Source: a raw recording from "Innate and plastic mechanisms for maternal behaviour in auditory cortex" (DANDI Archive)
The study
The authors image calcium in excitatory or inhibitory neurons of the auditory cortex of female mice while playing tones, recorded pup distress calls, or calls morphed in tempo. They ask how much of the cortex's sensitivity to pup calls is innate and how experience with pups and oxytocin shape it.

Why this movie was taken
It is one of many recordings from virgin females imaged at baseline, at first pup retrieval and 24 h later. This C57BL/6 female was co-housed with a mother and litter, tested for retrieval every 12 h, and imaged in vivo 24 h after she first retrieved. Prototypical calls (most common inter-syllable interval; session name lists 71b, j6a, 61f) were played; sound times are not stored. One grey two-photon panel shows a calcium indicator (type not recorded) in inhibitory neurons; brighter means more calcium, which rises with firing. The clip covers 58.11 s (228 frames, about 3.9 per s), an excerpt of raw frames 275-508 of 1220. A 7-frame (1.8 s) running mean and smoothing blur fast events; fine flicker is photon noise. Contrast is fixed; motion and bleaching are uncorrected. Scale unknown; the view may be rotated or mirrored. The excerpt was not chosen for its content and may be uneventful.

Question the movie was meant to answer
Do inhibitory neurons change in brightness during a session of prototypical pup calls at this stage of co-housing, and if so which cells and when?

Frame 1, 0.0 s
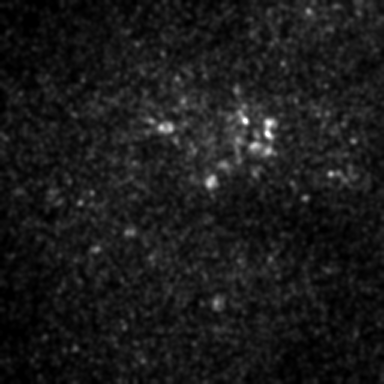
Inhibitory interneurons of the auditory cortex, a minority scattered among unlabelled excitatory cells, are the only neurons reporting here. They release GABA onto pyramidal cells and onto one another, and work in other preparations shows that this sets how strongly, how briefly and how selectively the cortex answers sound. When an interneuron fires, calcium enters through voltage-gated channels and its indicator brightens, then fades over roughly a second as pumps and buffers clear the calcium. In other studies, maternal experience and oxytocin alter cortical inhibition, so this female, a day after her first retrieval, offers a test of whether prototypical pup calls engage these cells.

At the start, a few interneurons stand out from dim neuropil: a tight cluster of bright bodies, a compact soma beside it, and a more isolated cell whose rim outshines its centre, as expected if the indicator is kept out of the nucleus. Short streaks near the cluster are probably dendrites, and several fainter bodies lie farther out. One frame cannot separate firing from high indicator expression or good focus, so this brightness is only a baseline. With call times unknown, the informative sign will be a cell that rises and falls independently of its neighbours.

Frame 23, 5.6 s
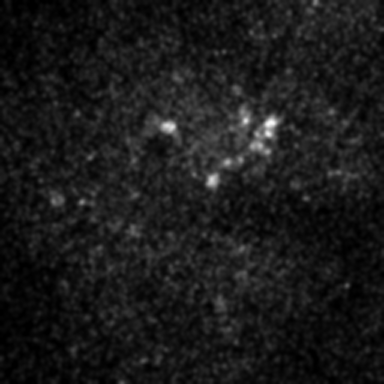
The compact soma gives the first weak sign of an interneuron firing. It holds its level for about 3 s, then brightens by roughly 30% between 3.1 and 4.6 s while keeping its outline, and the faint structures around it hold their pattern over that time. A small burst of firing would look like this. Its fall after 5 s cannot be read as calcium clearance, because the tissue then starts to move. Two faint outlying cells, one below the compact soma and one toward the far side, fade within the first 2 s, too weak to tell falling calcium from noise or drift.

From about 5.0 to 5.6 s many structures change together: the cluster's bodies alter in outline, spots appear between it and the compact soma, the isolated cell brightens, and a faint ring-shaped soma emerges far off. Firing raises brightness without reshaping a cell, so the brain probably moved, perhaps as the animal stirred, bringing a different depth into focus. Movement also activates VIP interneurons in mouse auditory cortex (PMC6751373), so real activity may be hidden within it. The isolated cell's dim centre has filled in, weakening the earlier nuclear-exclusion reading.

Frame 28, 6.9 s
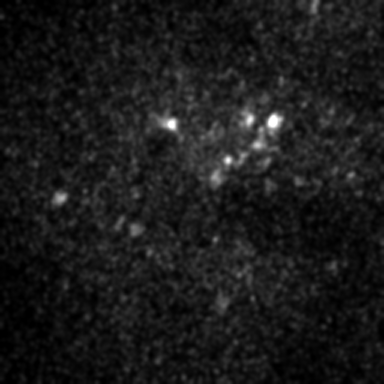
The interneurons are still being sampled at a shifting depth, so no brightness change here can be assigned to firing. The compact soma fades and spreads while the small body beside it sharpens into a bright bead, and a thin crooked process, probably a dendrite, emerges between that bead and the cluster. At the cluster's far end, several spots give way to one bright, rounded body, its neighbour briefly looks ring-like, and the isolated cell shows a tapering extension. These changes of shape come with a shared sideways shift of about half the compact soma's width, which fits tissue movement; the 1.8 s averaging would stretch a quick jolt into this gradual cross-fade.

The distant ring-shaped soma brightens steadily and its centre fills in, and another soma between it and the compact soma becomes clearer. Either could be gaining calcium, but both rise along with the refocusing. If the far soma decays while its neighbours hold steady, firing becomes more plausible.

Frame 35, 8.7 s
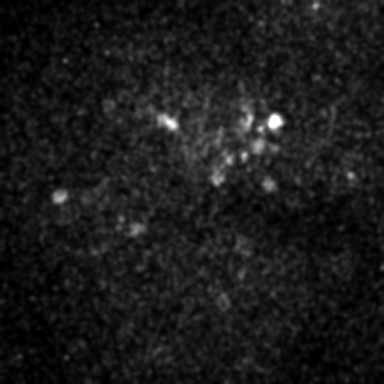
The distant soma does not show the decay that would have pointed to a brief burst of firing. It stays bright and round from 6.9 to 8.7 s, so it either sits in better focus or fires steadily, and focus is the simpler reading because other cells are still changing shape. The isolated cell lengthens into a two-lobed body, the ring-like neighbour becomes a curved strip, and the crooked process gives way to a separate spot, all with little sideways movement. The imaging plane is therefore probably still drifting in depth, cutting the same somata and dendrites at new levels.

The bead beside the compact soma loses much of its brightness around 8 s, while a soma below the cluster grows clearer from about 7.2 s. Opposite changes in neighbours could mean one interneuron quieting as another is recruited, but tissue moving through focus would do the same. The cluster's brightest body stays intense and rounds out slightly, without a distinct transient. No response to pup calls can yet be identified.

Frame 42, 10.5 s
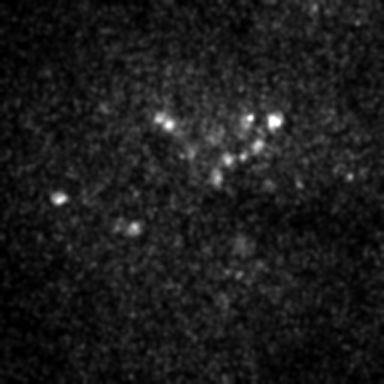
The interneurons are still passing through the imaging plane, and one cell now gives a weak candidate for a calcium transient. The soma below the cluster, which grew clearer from about 7.2 s, begins to fade at about 8.7 s and is faint by 10.5 s. A rise and fall over about 3 s would suit a short bout of firing followed by calcium clearance. Its decline, however, coincides with refocusing elsewhere: the isolated cell's two lobes separate into distinct spots, the curved strip contracts to a bright point, and the bodies between the cluster and the compact soma tighten, the bead beside it regaining brightness. Depth drift explains all of these together.

The distant soma and the one between it and the compact soma become brighter and more compact, again without decay. The cluster's brightest body shows no transient, though its near-saturated signal could hide one. A coordinated response to pup calls remains unsupported.

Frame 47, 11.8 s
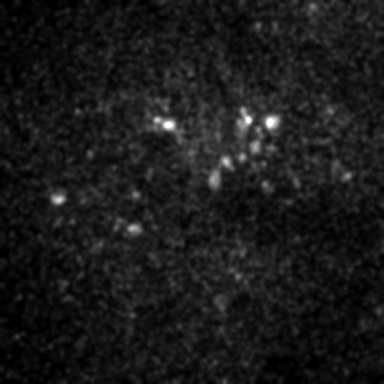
The tissue now begins to slide back toward its starting position, so the interneurons' fading cannot be read as the end of firing. The distant soma weakens after about 11 s, which could be calcium clearing after sustained activity. However, the soma between it and the compact soma also fades and flattens, as do two small bodies in the chain leading to the cluster, so the earlier test of decay against steady neighbours is not met.

The isolated cell's inner lobe becomes dominant around 11.3 s while its outer lobe shrinks. If both belong to one cell, a somatic calcium rise should not favour one lobe so sharply, so a changing optical section is more likely. The former curved strip's bright point likewise gains a second spot from about 11.0 s and becomes a bent, process-like shape, probably a dendrite or a cell edge entering focus. The cluster moves back by about a third of its earlier displacement while the isolated cell barely moves, consistent with uneven tissue motion. No call response is evident.

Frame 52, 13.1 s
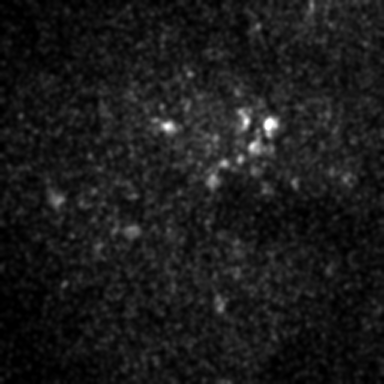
The interneurons split into faders and brighteners because the tissue is returning toward the section seen at the start, not because calls recruit some cells and quiet others. By 13.1 s the sideways shift is almost gone. The distant soma keeps dimming and spreads into a ragged patch, and the soma between it and the compact soma becomes broad and faint. Calcium clearance should dim a cell without changing its outline, so this weakens the idea that the distant cell had stopped firing. The isolated cell nearly loses its outer lobe, then its main lobe dims by 13.1 s.

Meanwhile, the chain body nearest the cluster brightens steadily from about 12.3 s, the best candidate here for a calcium rise. Yet a faint round body emerges just beside it, where one lay at the start, the cluster's brightest body grows a small extension, and a soma far below the chain sharpens, so refocusing is also under way. The bent, process-like shape smooths into a crescent, more like the rim of a soma than a dendrite. No call response can be identified.

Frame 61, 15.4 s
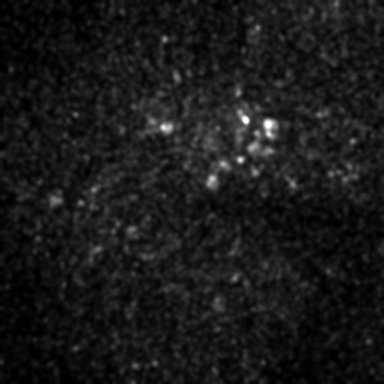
The interneurons are now back close to the section seen at the start, so brightness changes from here are less easily blamed on movement. The faint body beside the chain becomes more distinct, the cluster's brightest body resolves into two lobes as in the first frame, and small spots re-emerge beyond the cluster. The chain body nearest the cluster, the best candidate at 13.1 s, peaks near 13.6 s and then dims and flattens within about a second. That could be a brief bout of firing followed by calcium clearance, but the last of the refocusing overlaps it, so it stays uncertain.

The small bead in the chain brightens and tightens from about 14.3 s, and the compact soma also sharpens. The bead was bright while the tissue was displaced, so residual displacement may contribute as much as activity. The crescent condenses into an intense point with a thin tail, roughly in line with a spot beyond it; this weakens my soma-rim reading and again suggests a dendrite.

The soma nearer the distant one and the soma far below the chain continue to fade. No call response is evident.

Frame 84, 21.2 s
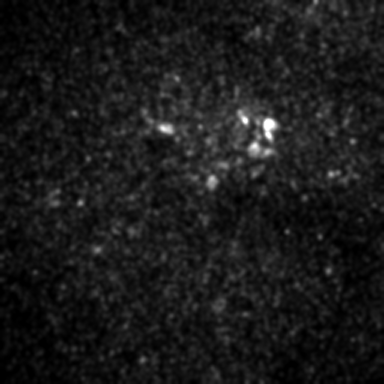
Between about 20.2 and 21.2 s one cluster interneuron shows a convincing calcium rise, with smaller gains in its neighbours. The larger lobe of the cluster's brightest body, which had weakened from about 17.4 to 19.2 s, nearly doubles in brightness and looks rounder. Its smaller lobe, the chain body nearest the cluster and the isolated cell also gain, while the compact soma changes little. The tissue has settled by about 17 s, and the faint landmarks around the cluster keep the same pattern through the rise, so refocusing is a poor explanation. Some of the rounding may come from the near-saturated signal. A common excitatory drive is plausible, whether from sound or from arousal; without call times the two cannot be told apart, and a smooth decay with stable surroundings is the next test.

Earlier, the small bead fades within about 2 s and is lost by 18.4 s. It was bright while the tissue was displaced and dims as the last of that displacement resolves, so loss of focus explains it better than calcium clearance. The distant soma breaks into faint spots, as the section returns to that of the start.

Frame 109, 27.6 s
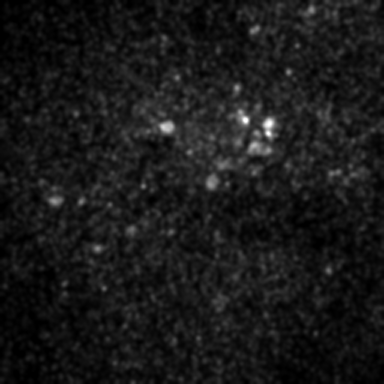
The chain body nearest the cluster now gives the clearest calcium transient so far. It brightens after 22.3 s, peaks near 24.1 s at about two and a half times its earlier level, and loses half of that rise over the next 2 s, staying in place and largely keeping its outline until it flattens at 27.6 s. Faint landmarks elsewhere hold their pattern, so a bout of firing followed by calcium clearance is the best account.

The larger lobe of the cluster's brightest body follows a different course: it eases by 23.3 s, is intense again from 24.6 to 26.6 s, then weakens. The brightening at 21.2 s is therefore not one shared event with one shared decay; it looks more like two bursts in the lobe with the chain body's own burst overlapping them. The two cells may share some input without firing in lockstep.

The isolated cell is harder to read. It goes from elongated to two-lobed, dims by 26.6 s and returns as a rounder body, a change of shape that points to slight local refocusing. The distant soma slowly brightens from faint spots through a ring into a compact oval. No rise can be assigned to calls.

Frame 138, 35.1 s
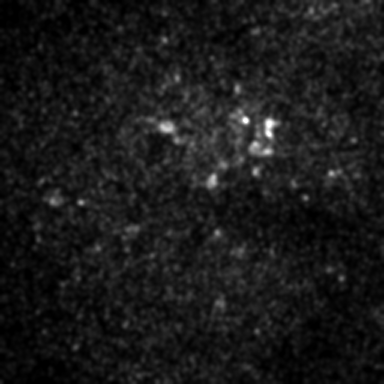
The two-lobed body in the cluster dims by about 28.9 to 30.2 s and then recovers in two steps, as two separate structures would. Its lobe nearer the chain brightens by 31.2 s, and the other becomes intense only by 33.8 s. The two recoveries probably differ in cause. The faint landmarks shift slightly around 29 to 30 s and are restored by 31.5 s, so the nearer lobe's dip and return can be explained by focus. The farther lobe nearly doubles in brightness after 32.5 s, when those landmarks are steady, so renewed firing is more likely there.

Focus also explains several smaller changes near 29 s. The compact soma looks faintly ring-like at 28.9 s, as a section through an indicator-poor nucleus would, then becomes narrower and brighter. The isolated cell brightens at 31.2 s, dims, and extends a tapering process, probably a proximal dendrite. The distant soma nearly vanishes and returns as a ragged ring and patch, while the small spot beside it sharpens.

The chain body nearest the cluster rises only slightly, near 33 s, and its two parts become more distinct. No response to calls can be assigned.

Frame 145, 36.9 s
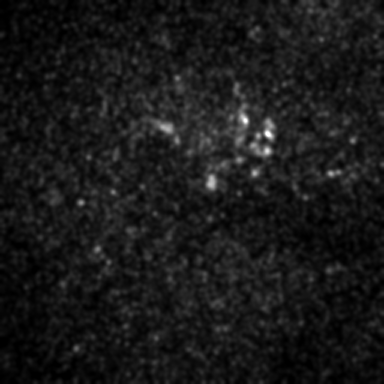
The cluster lobe farther from the chain now falls as calcium clearance would make it fall. It fades from about 35.6 s, losing half of its rise within about a second, and its side extension goes with it. The lobe nearer the chain stays intense and the faint landmarks around the cluster match as well as at any time, so a new depth is unlikely to be the cause. Calcium falling in one soma should dim both lobes if they belonged to one cell; this strengthens the case for two separate cells or structures, one of them active.

The chain body behaves like the farther lobe: it dims and opens into a curved rim, while the small end beside it brightens. A small spot also emerges beside the nearer lobe by 35.8 to 36.4 s. The neighbouring brightening end could be another interneuron becoming active, or part of the same cell seen better once the body dims.

The isolated cell dims and narrows along its tapering process, and the intense point beside the cluster stretches into a broken line, both suggesting dendrites near the plane. The distant soma fades, whereas the compact soma holds steady. None of these changes can be timed against a call.

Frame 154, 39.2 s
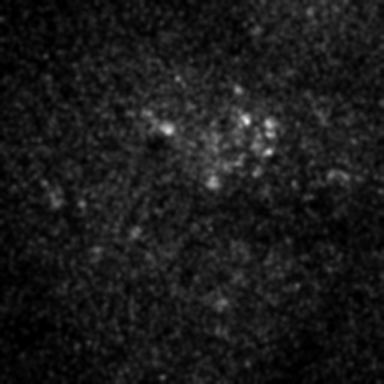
The isolated interneuron gives the clearest rise of this interval, but the section through the tissue changes with it. Its soma brightens from about 37.9 s, stays bright through 38.9 s and softens slightly by 39.2 s, which a short bout of firing could produce. Over the same time it becomes rounder, the bead beside it disappears and its tapering process breaks into a separate spot, as if the plane moved back from dendrite to soma.

The two-lobed body changes the other way: the lobe nearer the chain loses its intensity by 39.2 s, leaving both lobes similar. The compact soma broadens and dims, and two spots beyond the cluster join into an arch, perhaps a soma's rim. The distant soma and a soma far below the chain re-emerge.

The neuropil between the isolated cell and the compact soma also brightens diffusely from about 38.4 s. Calcium in fine interneuron processes could do this, but so could structures just out of focus. No call response can be assigned.

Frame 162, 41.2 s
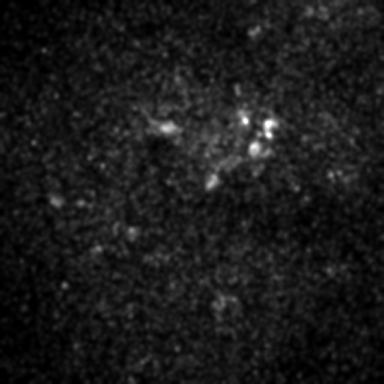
The chain body nearest the cluster shows a strong rise, but its start overlaps a brief movement of the tissue. The faint landmarks lose their pattern around 40 to 40.7 s and are nearly restored by 41.2 s, a smaller and shorter disturbance than the one that began near 5 s. The body fills in from 39.4 s and is intense and rounded by 41.0 s, while the bright end beside it fades. With the tissue nearly back in place it is still well above its level at 38 s, so refocusing alone is unlikely to account for it and a calcium rise is plausible.

The two-lobed body also recovers: the lobe farther from the chain grows by 39.9 s, the nearer one becomes intense by 41.0 to 41.2 s. The nearer lobe dimmed and returned with the landmarks, so focus explains it; the farther lobe instead keeps climbing, alongside the chain body, which would suit shared drive.

Shape changes elsewhere follow the movement. The compact soma narrows as a strand, probably a dendrite, links it toward the chain by 39.9 s, then broadens and softens. The isolated cell lengthens and regains its continuous tapering process. The arch breaks into spots, weakening the soma-rim idea. A slow fall in the rounded body with stable surroundings would favour firing; no call response can be assigned yet.

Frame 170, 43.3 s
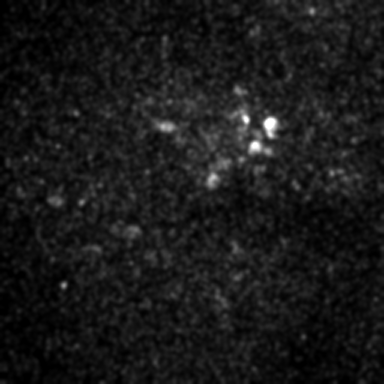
The cluster lobe farther from the chain gains calcium strongly, the most marked rise in this cell so far. It turns from an irregular patch into an intense, rounded body between 41.5 and 42.2 s, over two and a half times its level near 37 s, and stays bright to 43.3 s. At 42 s the faint landmarks are back in their usual pattern, so the plane is probably not the cause; a slight refocus near 43 s is much smaller than the change in the lobe. A sustained bout of firing fits best, and near-saturation probably makes the body look rounder and could hide an early decay. Its partner lobe stays as a short tail, again favouring two separate structures.

The chain body peaks alongside it and holds a plateau to 43.3 s, becoming more angular as the small body beside it sharpens, so its fall is still to come. Two neighbouring interneurons high together suggest shared input, from sound, arousal or local excitation.

Elsewhere, the isolated cell loses its tapering process by 42.0 s and dims, the strand from the compact soma breaks into patches, and the soma far below the chain fades. Small remaining movements of the tissue explain these. No rise can be assigned to a call.

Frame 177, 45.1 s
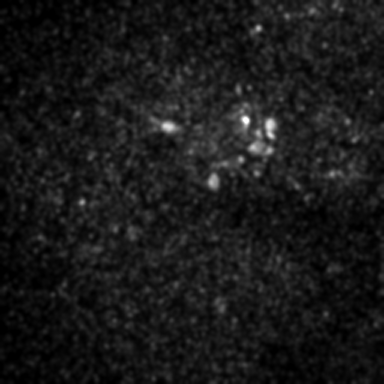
The cluster lobe and the chain body now fall together, as two interneurons would when a shared bout of firing ends. The lobe farther from the chain loses its rounded intensity mainly by 44.5 s, leaving a narrower body nearly matched by its partner. The chain body dims from about 43.8 s, broadens and flattens as the small body beside it strengthens. Each loses half of its rise about 1.5 s after the peak, a plausible pace for calcium clearance, and the faint landmarks are in their usual pattern by 44.3 s. This supports firing over refocusing. The apparent change of outline is at least partly what a bright, near-saturated soma does as it dims toward its neighbours' level.

The isolated cell instead brightens from about 44.0 s as its tapering process returns, and the patch above the compact soma thins into a strand leading to a sharpened bead, probably a dendrite. These smaller changes may reflect recovery from the slight refocus near 43 s. The distant soma and its nearer neighbour fade, while a thin beaded process emerges beyond the cluster. The shared fall is not timed against any call, so its trigger stays unknown.

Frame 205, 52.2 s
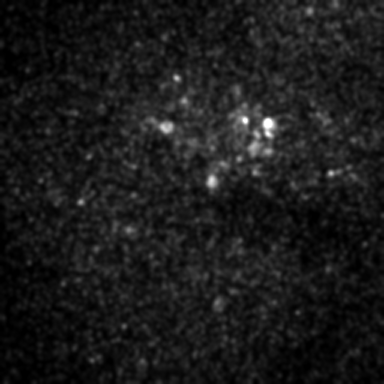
The cluster lobe farther from the chain rises again, repeating the bouts seen near 22, 25, 34 and 42 s, so repeated firing in one interneuron is now the better account. It is dim and irregular at 47.4 s, recovers by 48.6 s, is intense and round at 49.9 s, dips near 51.2 s, then is intense again at 52.2 s. The faint landmarks hold their pattern throughout, and its partner stays a short, separate tail. It looks rounder whenever it is bright, but it stays in the same place, and near-saturation would round it in any case.

The chain body does not join in this time: it stays near its resting level, so whatever drives the lobe here does not reach both cells. Between 50.9 and 52.2 s the lobe and the compact soma brighten together, which common drive could produce.

The isolated cell first dims, then returns round with a rim brighter than its centre, as indicator kept out of the nucleus would look, and with its process broken off, so its section has probably shifted a little. New spots, perhaps dendrites, appear near it from 49.9 s. No rise can be linked to a call.

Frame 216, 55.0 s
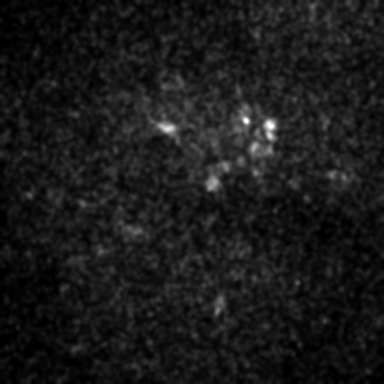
The three interneurons that brightened together by 52.2 s now part ways, which weakens the case for a common drive. The compact soma dims from about 52.7 s and broadens. The cluster lobe farther from the chain stays intense until about 54.0 s, then softens and becomes angular by 55.0 s, leaving its partner closer to it in brightness. The isolated cell instead grows a little brighter at its centre from about 53.8 s. The landmarks are steady until about 54 s and then change modestly, so the compact soma's early fall may be calcium clearing, whereas the lobe's decline after 54 s mixes possible clearance with a real shift of the plane.

The isolated cell also changes from round to a spindle with tapering processes at both ends, as the nearby spots fade. The plane is probably passing through its soma and proximal dendrites together, a view that would suit a bipolar interneuron, though shape alone cannot assign its type. The chain body nearest the cluster opens into a curved rim, and the soma far below the chain narrows. No call response can be assigned.

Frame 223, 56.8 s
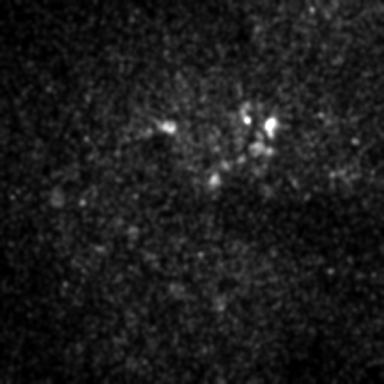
The cluster lobe farther from the chain brightens once more, mainly from 56.3 to 56.8 s, and this time its partner joins it in one tapered body instead of staying a separate tail. The tissue is recovering from the small shift near 55 s, and the partner has tended to dim and return with such shifts, so refocusing could lift it while firing lifts the lobe. A calcium rise filling a soma and its proximal dendrite would also look like this, so whether the two lobes are one cell or two stays open. The compact soma also brightens modestly from about 56.3 s, nearly in step with that lobe, as shared drive would predict. It narrows as it does so, however, and the isolated cell shows no clear gain.

The smaller changes fit the moving section. The isolated cell loses its process toward the chain and becomes blunter and two-lobed, while a faint process emerges on its opposite side. The chain body's curved rim fills into a compact body with a bead beside it. The soma far below the chain fades from 55.8 s, and a dim, round soma appears beyond the isolated cell by 56.3 s. No call response can be assigned.

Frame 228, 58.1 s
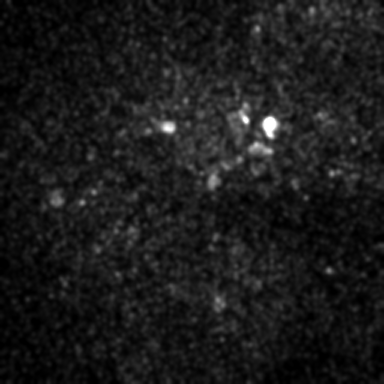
The cluster lobe farther from the chain continues its latest rise, becoming a large, round, near-saturated body by about 57.6 s while its partner remains attached as a short tail. It climbs to one of its highest levels in the excerpt, and after the small shift near 55 s the faint landmarks are close to their usual pattern, so a burst filling the soma with calcium is the better account. Comparable rises near 22, 25, 34, 42, 50 and 53 s make this the strongest case here for an interneuron that fires repeatedly. The excerpt ends before any decay, so this last rise cannot be tested by its fall.

The compact soma instead dims steadily from about 57.1 s, and the chain body stays near its resting level, so the shared drive suggested at 56.8 s loses support. The isolated cell shortens as its processes fade, a diffuse body emerges beside the streak-like dendrite from 57.6 s, and a faint ring appears below the chain body, perhaps a soma around its nucleus. These smaller changes fit slight refocusing. Without call times, no interneuron here can be shown to respond to pup calls, nor can a response be excluded.

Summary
Auditory cortical inhibitory interneurons release GABA onto excitatory cells and one another, and work elsewhere shows that this shapes how cortex responds to sound. Firing admits calcium and brightens their indicator. Here a tight cluster, a chain of bodies leading to a compact soma, and an isolated cell stayed visible against dim neuropil throughout. From about 5 to 14 s the brain shifted by up to roughly half a soma width and another depth came into focus, so somata and processes changed shape together. The tissue was back by about 14 to 17 s and then stayed nearly still, apart from small disturbances near 29, 40, 43 and 55 s. Against that steady background one cluster lobe brightened repeatedly, peaking near 22, 25, 34, 42, 50 and 53 s and rising again from 56 s to the end. A nearby chain body rose strongly near 24 and 42 to 43 s and fell with a half-time of 1.5 to 2 s. Other cells changed less, and no population-wide response emerged.

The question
Yes, at least two interneurons change in brightness in a way that fits calcium and firing: the cluster lobe farther from the chain and the chain body nearest the cluster. Their rises of roughly two- to threefold were the largest of any structure after the movement, were confined mainly to these compact bodies, and mostly occurred while faint landmarks around them held their pattern; focus explained little of their course. Confidence in firing is moderate to high for the chain body at 24 s and for the lobe's repeated rises, and low for brightness changes between 5 and 14 s, when depth changed. The lobe nearer the chain, by contrast, partly follows focus. Whether pup calls caused any of this remains unanswered, because call times are missing, and with no other stage shown, co-housing effects cannot be judged.

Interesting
1. The cluster lobe's rises came at irregular intervals of about 3 to 9 s. Repeated calls, arousal, movement or spontaneous bursts could each drive them. Confidence that this is firing is moderate; confidence in any trigger is low. Call times with pupil or locomotion records would separate the causes, and a calcium-independent reference would rule out remaining depth effects.

2. The lobe and the chain body were high together near 22 to 27 and 41 to 44 s, but the chain body stayed at rest during the lobe's rises after 49 s. They may share an input that is only sometimes strong enough for both, or be tuned to different features of the sound. Confidence is low to moderate; many repeats aligned to calls, or paired recordings in slices, would test shared input and coupling.

3. The isolated cell looked like a spindle with processes at both ends at 55.0 s, possibly a bipolar interneuron. Bipolar VIP cells are a major cortical interneuron group (PMC4067953), and VIP cells mostly target somatostatin interneurons and become active during movement (PMC6751373). Confidence is low to moderate for the shape and low for the type; a depth stack and post-hoc VIP staining would test both.

